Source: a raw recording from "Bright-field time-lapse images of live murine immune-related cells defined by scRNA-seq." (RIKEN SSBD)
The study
The depositors filmed single live mouse cells, then isolated each with an automated cell picker and profiled it by single-cell RNA sequencing, which gave its type. One set covers three cell lines (T cell, leukemia, hematopoietic progenitor); another covers primary blood CD4+ T, CD8+ T and B cells.

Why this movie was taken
It is one of many single-cell recordings in a collection pairing label-free images with sequencing-defined cell types, and was not chosen for any event. This cell was typed as the leukemia line; the three lines were apparently imaged as a mixture (inferred from the file name). Greyscale bright field, inverted microscope (Nikon Ti2-E), 20x objective, one focal plane; brightness is optical contrast and depends on focus, not a reporter. There are 30 frames, 1 min apart, 0 to 29 min. The 32 x 32 µm crop, enlarged 4x (bicubic; 0.08 µm per pixel as shown), appears re-centred on the cell in each frame, so travel across the dish cannot be read. No treatment or control is recorded; medium, temperature and substrate are unknown. Contrast is fixed; no frames were dropped or averaged.

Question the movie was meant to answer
What do the outline, internal texture and surface of this cell look like from minute to minute, and do they change over 29 min?

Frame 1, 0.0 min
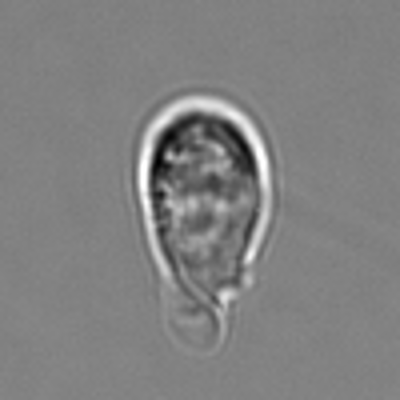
This is a single mouse leukemia cell, a blood-lineage cell typed by sequencing after filming. Such cells usually carry a large nucleus in a thin layer of cytoplasm packed with mitochondria and vesicles. Beneath the membrane, an actin-myosin cortex sets the shape: even tension keeps the cell round, while local weakening or actin assembly lets it bulge or crawl. With no label, contrast comes from refractive index and focus, so the recording tests how steady the outline, surface and interior stay over 29 minutes.

The cell is already polarised, its body a pear about 17 µm long and 11 µm wide, tapering toward one end. From that end extends a pale, smooth, rounded lobe about 5 µm across, which lacks the granules filling the body. Organelle-free cytoplasm of this kind would fit a bleb, where pressure lifts membrane off the cortex, or a thin actin-driven pseudopod; an attached vesicle or fragment is also possible. Small refractile knobs beside the neck are probably further surface projections. A very faint straight line runs away from one flank, and could be an out-of-focus membrane tether or fibre. The smooth, continuous edge elsewhere suggests a taut cortex, and the cell looks intact. The mottled interior shows no clear nuclear boundary. One frame cannot say whether the lobe is growing or retracting, or whether it leads or trails.

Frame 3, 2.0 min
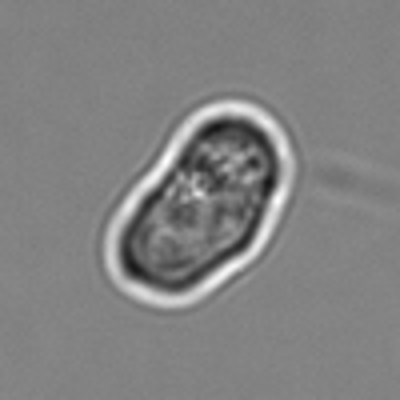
The cell is crawling as well as remodelling its shape, which points to an active actin-myosin cortex rather than a fixed pear form. Followed against the stationary background texture, its centre moves about 5 µm in each of these two minutes. By 1 min it has shortened to a compact body about 11 by 13 µm, and the smooth lobe has been replaced by a small, creased fringe on one flank. By 2 min it has lengthened again to roughly 18 by 10 µm, with a shallow waist, and a broad, blunt end has advanced several micrometres past the fringe.

The lobe was therefore transient. Retraction of a bleb or pseudopod fits best, though shedding between frames cannot be excluded. Cell contents, perhaps including the nucleus, now fill the new end, probably pushed there by contraction near the waist. Coarse granules cluster in the opposite half and at the waist, leaving the new end more finely textured. The faint line is now a clear blurred pair joining the flank, and by 2 min it meets the cell near the granule-rich end, as an out-of-focus membrane tether would. In the first minute the cell moved toward the side where this line runs, and only then toward the fringed side, so its course is not yet settled. The intact edge argues against lysis.

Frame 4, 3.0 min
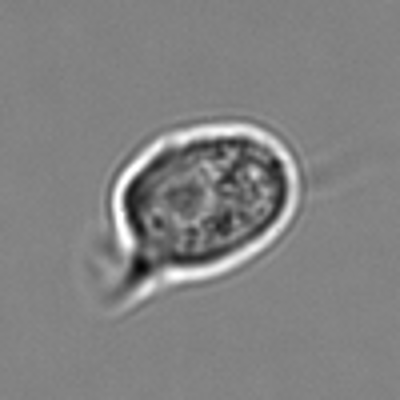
The cell has brought its rear forward into one compact oval, about 15 by 11 µm, and sent out a short, tapered projection about 4-5 µm long from the end that was broad and blunt at 2 min. On the dish that end has hardly shifted, while the opposite, granule-rich end has advanced about 5 µm. The cell therefore shortened mainly by retracting its rear, not by withdrawing its front, as expected if cortical contraction there squeezes the contents forward.

The projection is dense at its base, and its tip fades into a faint, fan-like veil, so part of it probably lies above or below focus. A thin actin-rich sheet seen partly edge-on fits better than a rounded bleb. Because the cell moved toward this pole, with the faint tether line now leaving the opposite one, the projection is probably at the front, and a membrane tail being drawn in is less likely.

Coarse granules remain mostly in the half opposite the projection, with some along its flank, so internal polarity largely survives the reshaping. A smoother, rounded region about 4 µm across lies nearer the projection and may be part of the nucleus, but its identity is uncertain.

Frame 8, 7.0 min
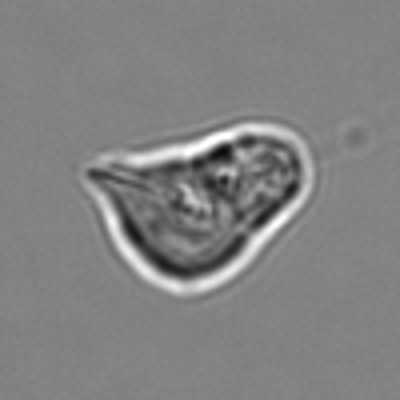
The cell probes at one pole for three minutes and then lunges, moving its whole body about 13 µm toward that pole between 6 and 7 min after shifting less than 2 µm in each minute before. The narrow projection becomes two short prongs joined by a faint web at 4 min, a small triangular sheet at 5 min and a neck leading to a blurred, pale lobe at 6 min. By 7 min the body covers the ground where the lobe had been and the rear has advanced nearly as far, so this was crawling and not only cytoplasm shifting forward. The protrusive pole is therefore the front. The cell is about 18 µm long, broad in front with a shallow waist, and its pointed, ridged corner is probably folded membrane or an actin-rich sheet.

Coarse granules stay in the rear half and around the waist, where myosin contraction may be driving the rear forward. That suits crawling leukocytes: in T cells, endo-lysosomes and mitochondria gather at the rear (PMC13503823). The faint line trails from the rear and, from 1 to 6 min, swings about nearly one point on the dish, as a tether pinned there would. The small round body behind the cell at 7 min lies on this line, so it is probably a bead of membrane on the tether; vesicles are known to form on such trailing fibres (PMC9786993).

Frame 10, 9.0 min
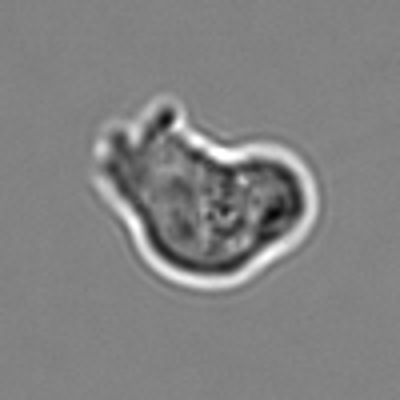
The cell pauses where its lunge took it, its centre moving less than 1 µm by 8 min, and then begins a new round of protrusion at the same pole. By 8 min the ridged corner has been absorbed into a smooth, rounded front, with a waist setting off a smaller rear knob. By 9 min that pole carries two stubby prongs, about 2-3 µm long, with a lower-contrast sheet between them, while the body has drifted back only about 2 µm. Their dark ridges suggest actin-rich ruffles or folds partly edge-on, more than smooth pressure-driven blebs, much like the prongs at 4 min.

The coarse granules stay at the waist and toward the rear. Ahead of them lies a finer-textured region with a few dark smudges, probably the nucleus with nucleoli or dense chromatin, which would fit the nucleus-forward layout of crawling leukocytes. The concave waist probably marks cortical contraction. The small body on the tether is gone by 8 min although the cell has hardly moved, so it was not left behind by crawling; a dark spot now touches the rear edge in line with the tether, as if the bead had been drawn in.

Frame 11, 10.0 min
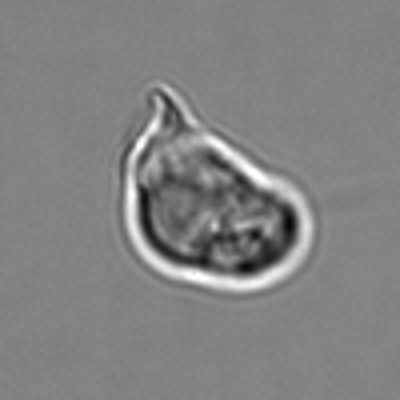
The cell has crawled about 6-7 µm within a minute toward the shoulder that carried the two prongs, and its body now covers the ground they had reached. Beyond it, the same shoulder bears one tapered projection about 3-4 µm long with a hooked tip. The prongs and the sheet between them were therefore probably absorbed as the body advanced, with the new projection extending ahead, although the denser prong may have persisted and been carried forward. Where the sheet had been, the edge is now smooth and continuous, as expected if actin support there was lost and cortical tension drew the membrane in.

The deep waist has nearly flattened and the rear knob has merged into a compact body about 15 by 10 µm. Local contraction at the waist has probably eased, although rolling could also change this outline. Coarse granules remain rearward, now gathered along one flank. A rounded, finer-textured area about 5 µm across lies ahead of them, strengthening the case for a forward nucleus. A faint line still extends beyond the rear, consistent with a thin membrane tether.

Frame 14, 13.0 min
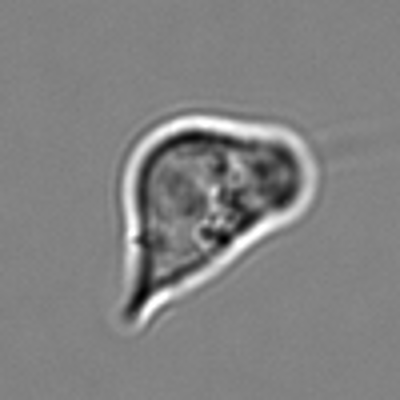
The cell keeps its front but shifts where that front protrudes, from one shoulder across to the other within three minutes. At 11 min the tapered projection is a folded sheet, its sharp ridge running back over the body. By 12 min it has opened into a wider sheet across the front, with a ridge about 7 µm long and a faint veil extending past it. By 13 min the original shoulder is smooth and rounded, and a dense spike about 3-4 µm long points from the opposite one. Probably actin assembly moved along the front while cortical tension withdrew the abandoned side, as when a crawling leukocyte steers. Simple rolling is less likely, because the coarse granules stay on the same flank.

The finer-textured region with dark smudges remains just behind the front, and granules now form a band behind it, supporting a forward nucleus. The waist and rear knob have returned, suggesting renewed contraction there. Faint lines persist beyond the rear throughout, favouring attached tethers or retraction fibres.

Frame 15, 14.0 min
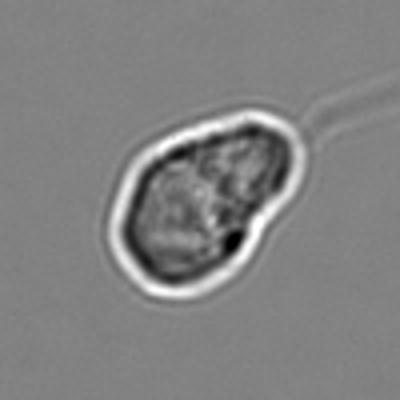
The cell has lunged about 10 µm within a minute along the line of its new spike, ending a third round of protrude, then fill. The rear advances about 9 µm as well, and the body now covers the ground the spike had reached, so the spike marked where the front was heading; simple retraction with rolling would not carry the cell there. The shoulder that bore it is a broad, smooth, rounded end, while the earlier shoulder has flattened into the flank. Probably the spike's membrane was absorbed as cytoplasm and the nucleus flowed toward it, completing the turn. The body is now about 16 by 11 µm.

The finer-textured region fills the front half, with granules behind it, so the internal order survives the turn. A shallow one-sided notch remains of the waist, and a very dark body about 1.5 µm across lies just ahead of it, perhaps a granule or vesicle cluster; its darkness may partly reflect focus.

The trailing structure is clearer, as paired faint lines curving away for at least 7 µm. That suits an out-of-focus membrane tether still drawn out behind the moving rear, with the bend perhaps recording the turn.

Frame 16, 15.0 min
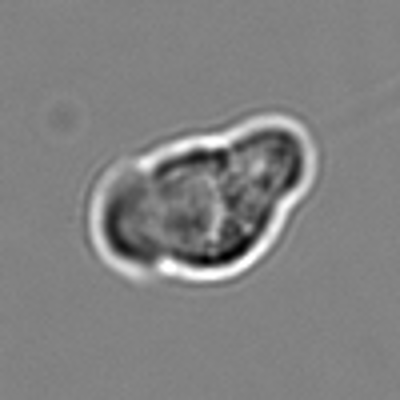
The cell has lunged again, about 11 µm within a minute with its rear advancing about as far, and now leads with a broad, smooth cap that looks like a different means of protrusion. The cap is about 9 µm wide and 4-5 µm deep, lacks coarse granules and meets the older outline at an abrupt break on each flank, unlike the earlier ridged prongs and sheets. That fits a large bleb, with pressure driving clear cytoplasm past a weakened cortex, although a blunt actin-filled pseudopod is possible. Its blurred shoulders suggest that part of it lies out of focus.

The waist now indents both flanks and the granule-filled rear knob stands out again, so renewed contraction there probably supplied the pressure and helped haul the rear forward. Just ahead of the granules, a pale arc borders the finer-textured region, probably the rear edge of the nucleus, which sits behind the cap and has not filled it.

The very dark body is no longer distinct, making a focus or edge effect more likely than a stable granule cluster. The tether is fainter but still visible, and a small out-of-focus body has come into view ahead of the cell.

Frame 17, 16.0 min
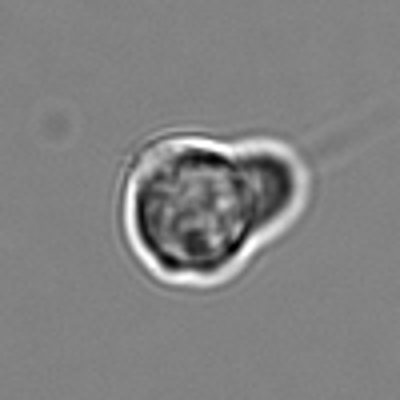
The cell has taken its cap back into a compact body within a minute, shortening from about 18 to 15 µm and rounding up to 10-12 µm across ahead of the rear knob. The flank breaks that marked the cap's base are gone, apart from perhaps a small notch on one side, and one front shoulder carries a creased, grainy margin. That suits a bleb whose cortex has re-formed and pulled in, wrinkling the membrane, with some contents probably advancing into the remainder. An actin pseudopod being withdrawn is also possible.

The rear knob is now smooth and almost granule-free beyond a sharp constriction, while the body looks coarsely mottled and the pale nuclear arc is lost. Granules may have been squeezed forward past the waist, but the knob's blurred edge suggests tilt or defocus, so this mixing is uncertain. A dark patch about 2 µm across near one flank is unidentified.

The paired tether lines are clearer again, reaching toward the knob, so their fading at 15 min was probably defocus and not loss.

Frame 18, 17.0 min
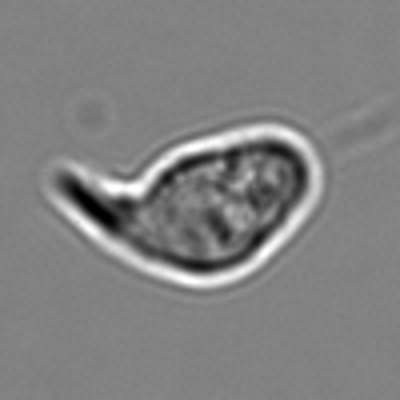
The cell has thrown out its longest protrusion yet, a narrow, dense projection about 7 µm long from the front, and stretched to about 21 µm overall within a minute. Its straight, dark core and the sharp notch on one side resemble the earlier ridged prongs more than a rounded bleb, so an actin-rich sheet seen edge-on or a stiff pseudopod is likely. Its density may partly reflect focus.

The constriction has relaxed, and the rear knob has merged into a smooth oval body. Coarse granules again occupy the rear, behind a finer-textured region that is probably the nucleus; the nearly granule-free knob at 16 min was therefore more likely tilt or defocus than lasting mixing.

The out-of-focus body ahead has kept its place on the dish since 15 min, so it serves as a fixed reference. The cell's centre moves about 4 µm toward its protrusive pole, but the rear advances only 1-2 µm, so most of this is the projection itself reaching out. The cell is probing ahead of a body that has not yet followed, with the tether still trailing behind.

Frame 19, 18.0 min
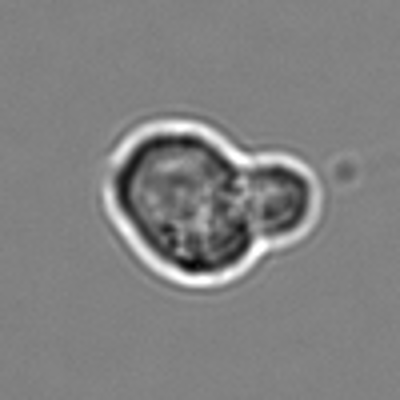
The cell has lunged about 10 µm within a minute along the line of its long projection, absorbing it into a broad, smooth front and completing another round of protrude, then fill. The rear advances about 7 µm, so the body really moved onto the ground the projection had reached. The cell has shortened to about 17 µm, with a body 11-13 µm across and a rear knob about 5-6 µm wide. The sharp constriction on both flanks suggests that myosin contraction there pushed cytoplasm, and probably the nucleus, forward as the projection's membrane was taken up.

A finer-textured region with dark smudges, probably the nucleus, fills the front. Coarse granules lie at the constriction and along one flank, where curved stripes may be folded membrane; the knob still holds texture, so it is not an empty bleb.

The stationary body that lay ahead at 17 min now falls inside the cell's outline and is hidden. The smaller, sharper body just behind the rear is a different object, some 11 µm from that spot. It lies on the tether, which continues faintly beyond it, so it is probably another membrane bead, like the one that followed the lunge at 7 min.

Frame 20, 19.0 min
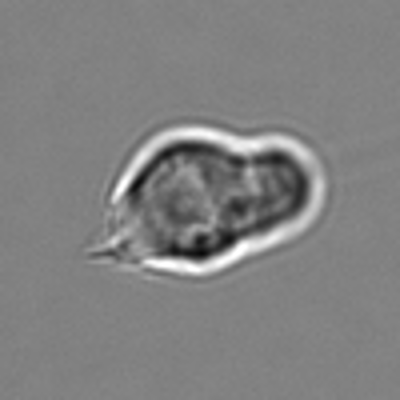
The cell has reopened its front into a thin protrusion within a minute of filling it, without advancing, so the cycle of protrude, then fill continues at the same pole. The thick, refractile edge is interrupted there for about 5 µm by a faint, creased sheet that ends in a sharp spike at one shoulder. This looks more like actin-rich sheet and ridge than a pressure-driven bleb, closer to 9 and 12 min than to the smooth cap at 15 min.

The deep constriction has eased to a shallow waist and the rear has broadened, reaching back about 2 µm, so contraction there has probably relaxed, although slight rolling could contribute. Granules still lie at the waist and along one flank. Pale, irregular boundaries partly outline a finer-textured region behind the sheet, again probably the nucleus.

Faint paired lines still trail beyond the rear. The small bead on them is gone, and the swollen rear now reaches the place where it lay, so the cell has probably covered or reabsorbed it.

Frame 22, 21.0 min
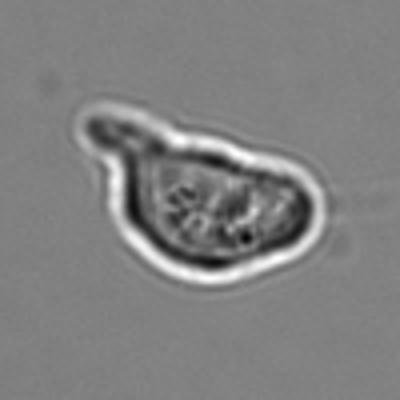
The cell has moved its protrusion across the front again, from the shoulder that carried the spike at 19 min to the opposite one, and by 21 min has lunged about 10 µm obliquely toward that side. By 20 min the spike and thin sheet are gone, and a blunt, blurred cap about 3-4 µm deep covers the front, with the cell advancing about 3 µm. By 21 min a finger about 7 µm long points ahead from the new shoulder, while the abandoned side is smooth and taut. Its blunt, thick-edged form suggests that cytoplasm fills it, so a pressure-driven pseudopod or elongated bleb fits better than a ridged sheet. Probably the cortex tightened on one side and yielded on the other, much as at 11-13 min, and the near-loss of the waist suggests that contraction there eased once the rear had followed.

Dark granules or short rods now appear in the front half, where the nucleus had been inferred. They may be organelles lying over it, or chromatin brought into focus, so the forward-nucleus reading is less secure. The tether lines are clear at 20 min and faint at 21 min, still trailing from the rear.

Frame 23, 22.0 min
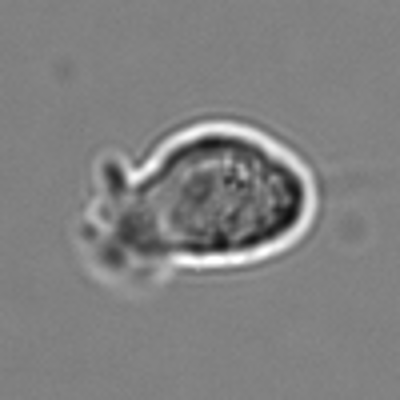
The cell has swapped its finger for a broad, ruffled front within a minute, and protrusion has swung back toward the opposite shoulder. A folded, blurred sheet about 8 µm across now spreads there, with a stub about 3 µm long beside it that may be the finger's remnant. The dense ridges and faint outer veil suggest actin-rich ruffles at different heights, although a collapsing bleb could also wrinkle this way. Behind the sheet, the smooth, thick-edged body implies that the cortex there remains taut.

Coarse granules are again gathered rearward. Ahead of them, a pale arc borders a finer-textured region with dark smudges, probably the nucleus, restoring confidence in its forward position and making the rods at 21 min likelier to have been overlying organelles.

The cell's centre has advanced about 2 µm toward the ruffled side. Two faint bodies, one ahead and one behind, hold their places on the dish, and the one behind lies exactly where the body ahead stood at 15-17 min. The cell has therefore passed over or under it without displacing it. That rules out cell and bodies drifting together, and a course that keeps following the protrusions makes flow an unlikely cause. The faint tether lines still trail behind.

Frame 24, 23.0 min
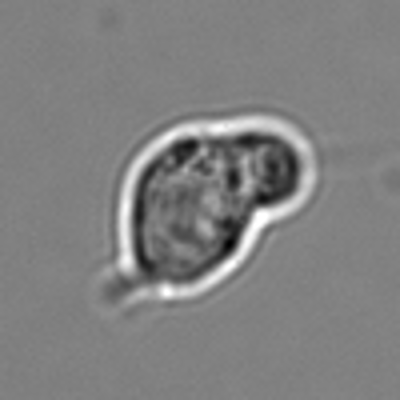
The cell has turned toward the shoulder where the ruffled sheet spread at 22 min and filled it, completing another round of protrude, then fill. The sheet and stub have given way to a smooth, rounded front, leaving one faint projection about 3 µm long at its leading corner. Probably cytoplasm and the nucleus flowed into the sheet as its membrane was absorbed and the abandoned shoulder tightened.

The cell's long axis has swung by roughly 30°, and the waist is deep on the inner side of the turn and shallow on the outer, setting off a rear knob. That suits one-sided myosin contraction, or simple bending. Granules crowd the waist and outer flank behind a finer-textured front, probably the nucleus.

The cell has moved about 5 µm along the new axis while both faint bodies stayed where they were on the dish. Its course turned with its protrusion, so this is crawling and steering; fluid flow is unlikely to follow the front in this way. The faint tether still trails from the knob.

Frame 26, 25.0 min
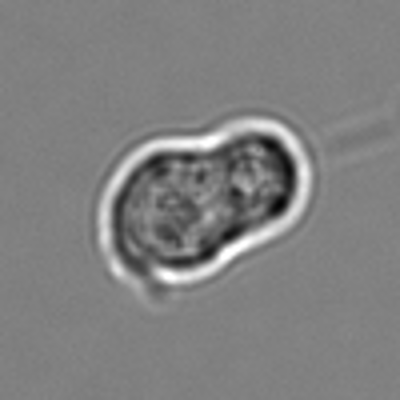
The cell has lunged and then recoiled. By 24 min it has moved about 9 µm along the line of its faint corner projection, rear included, and that projection has become a broad cap about 7 µm wide and 2-3 µm deep, ahead of a rounded, finer-textured region that is probably the nucleus. The granule-poor cap suits cytoplasm pushed past a yielding cortex, but its pointed corner suggests actin too, so a mixed pseudopod is plausible.

By 25 min both ends of the cell have slid back about 4 µm, in roughly the direction of the tether. The cap has merged into a smooth, rounded front, leaving a blurred stub on one shoulder, so much of it was probably withdrawn rather than used to advance. Perhaps the new front lost its grip and tension in the rear or the tether pulled the cell back; tethers of rolling neutrophils do bear load (PMC4928115). A thin crescent inside the front edge may be a cytoplasmic rim ahead of the nucleus. The long axis has swung partly back, the rear knob has broadened and the inner waist has become shallower, so one-sided contraction there probably eased.

The paired tether lines sharpen at 24 min and run up to the knob, strengthening the case for attachment.

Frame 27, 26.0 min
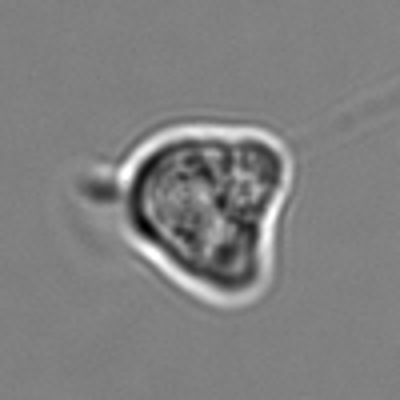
The cell has lunged again, about 8 µm within a minute, toward the shoulder that carried the stub, and in doing so has broken its front-to-rear symmetry. Its outline is now triangular and about 14 µm long, with a third, laterally placed corner lying just beyond the ground where the stub had stood. The corner's thick edge and granular contents show that it is already filled, so cytoplasm probably flowed in behind the stub, with cortical contraction supplying the push. A bulge through a yielding flank or partial rolling could give a similar triangle. The inner waist persists as a concavity between this corner and the rear knob.

Protrusion has meanwhile switched to the opposite shoulder. A dense stub about 3 µm long and a faint fan-like veil beside it suggest another actin-rich sheet, mostly out of focus. The cell therefore has two candidate fronts at once, one already filled and one still thin.

Coarse granules still largely separate the knob from the finer-textured region, probably the nucleus. The lateral corner holds a dark, round body nearly 2 µm across, perhaps a vesicle or granule cluster. The tether lines still point to the knob, so the rear has kept its identity.

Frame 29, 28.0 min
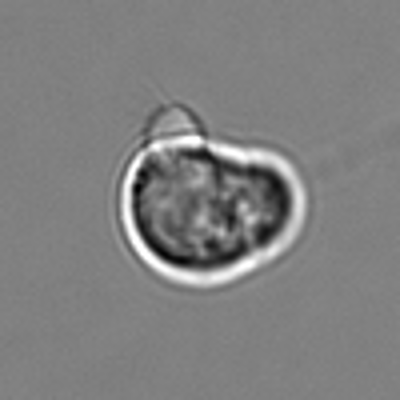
The cell has restored its front-to-rear axis, advanced, and then recoiled while switching the site and style of protrusion. By 27 min it has moved about 5 µm toward the dense stub and the filled lateral corner has merged into the body, so the thin protrusion led. The front carries two prongs, one sharp and one dense, with a concave, taut edge between them, as at 4 and 9 min. The waist now indents the opposite flank.

By 28 min the cell has slid back about 4-5 µm, roughly along the tether as at 25 min, and both prongs have been withdrawn into a smooth body about 15 by 12 µm. Losing its front grip under rearward tension would fit, but adhesion is not visible here. From the shoulder nearer the sharp prong rises a pale, granule-free dome, about 5 µm wide and 3 µm high, resembling the lobe at 0 min. The body's thick edge runs unbroken across its base, which fits a bleb lifted off remaining cortex; its thin, weakly refractile margin would equally suit a flat actin sheet. A fine line beyond its tip may be a filopodium or retraction fibre.

Coarse granules remain rearward, but a softer interior obscures the probable nucleus. The tether is faint but still visible.

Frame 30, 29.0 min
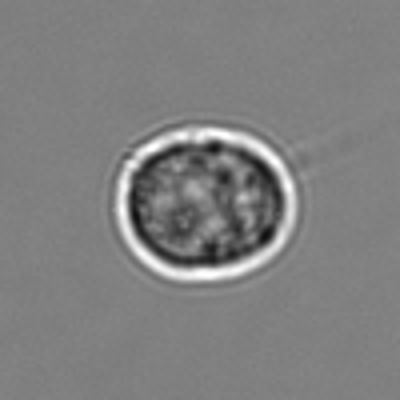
The cell has taken in its clear dome and relaxed its waist within a minute, leaving the roundest outline of the recording, a smooth oval about 14 by 12 µm. Two small breaks in the front edge, about 5 µm apart, match the width of the dome's base and probably mark where it joined the body. The edge between them is continuous, which fits a bleb whose cortex re-formed and contracted, or whose space the body filled; withdrawal of a flat actin sheet is also possible. Probably cortical tension is now nearly even and contraction at the waist has eased.

Rounding has not erased polarity: coarse granules still lie mainly rearward, and the paired tether lines are clearer again behind the cell, so their fading at 28 min was probably defocus. The probable nucleus has no clear boundary. Over 29 minutes the outline and front surface changed almost every minute, while the internal order largely persisted. Similar compact shapes came before new protrusions, so this is probably a pause, but the movie ends here.

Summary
This mouse leukemia cell is a polarised, crawling leukocyte that travels in bursts. Measured against the stationary background texture, it ended about 70 µm from where it began after a path of roughly 136 µm, averaging nearly 5 µm/min. It began as a pear with a clear lobe (0 min), changed course in the first minutes, and from about 3 min kept protruding at one pole. It often stayed almost in place while prongs, sheets or lobes formed and shifted there, then lunged 8-13 µm in a single minute (ending at 7, 14, 15, 18, 21, 24 and 26 min), with the rear following. Lunges usually took the body onto ground a protrusion had just reached, so switching protrusions between shoulders steered the cell. A waist and rear knob often accompanied filling, and myosin contraction there probably drove the rear and contents forward. Twice the cell slid back 4-5 µm (25 and 28 min). A tether trailed from the rear almost throughout. Coarse granules stayed mostly rearward behind a finer-textured region, probably the nucleus. At 29 min the cell was a nearly motionless smooth oval, still polarised inside. The outline gave no sign of lysis or division.

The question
The movie answers clearly for outline: it changes almost every minute, from pear (0 min) to hooked projection (10 min), 21 µm stretched form (17 min), ruffled front (22 min) and 14 by 12 µm oval (29 min). The front surface alternates between smooth, ridged and veil-like, while the remaining edge usually stays smooth and thick. Although the crop follows the cell, the fixed background shows that these changes accompany real travel.

It answers only partly for the interior. Coarse granules lie mainly rearward at 10, 17, 22 and 29 min, but fine texture varies with focus and tilt, and the nucleus is never firmly identified. One focal plane each minute cannot separate internal movement from rolling, nor show how each protrusion grew. One cell cannot represent the line: of three others from it, two also changed shape and travelled, while one stayed round and still.

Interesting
1. Protrusion comes before travel. The moves ending at 7, 10, 14, 18 and 24 min ran within about 25° of where the largest protrusion had pointed a minute earlier. The front uses both clear, rounded domes or caps (0, 15, 28 min) and ridged prongs or sheets (9, 12, 22 min), so the cell may mix pressure-driven blebs with actin-driven protrusions. I am fairly sure of the link to direction, less of the mechanisms. Imaging F-actin and membrane every few seconds, with Arp2/3 or myosin II inhibitors, would test them.

2. The waist often deepens as the front fills (8, 18, 23 min) and eases afterward. Myosin contraction may push the nucleus forward and free the rear for a lunge, or the waist may only mark a moving boundary. Confidence is low to moderate; label myosin and DNA and test whether contraction precedes movement.

3. The rear tether is visible from 0 to 29 min and early on swings as if pinned to the dish. Small beads appear on it after the lunges at 7 and 18 min and vanish within a minute. The backward slides run roughly along it, so it may pull on the cell, as tethers of rolling neutrophils do (PMC4928115); recoil of the cortex alone would look similar. Another cell of the line trails similar lines from a narrow rear. I am fairly sure the lines belong to the cell and unsure that they pull; membrane dye, focal stacks and cutting the tether with a laser would decide.

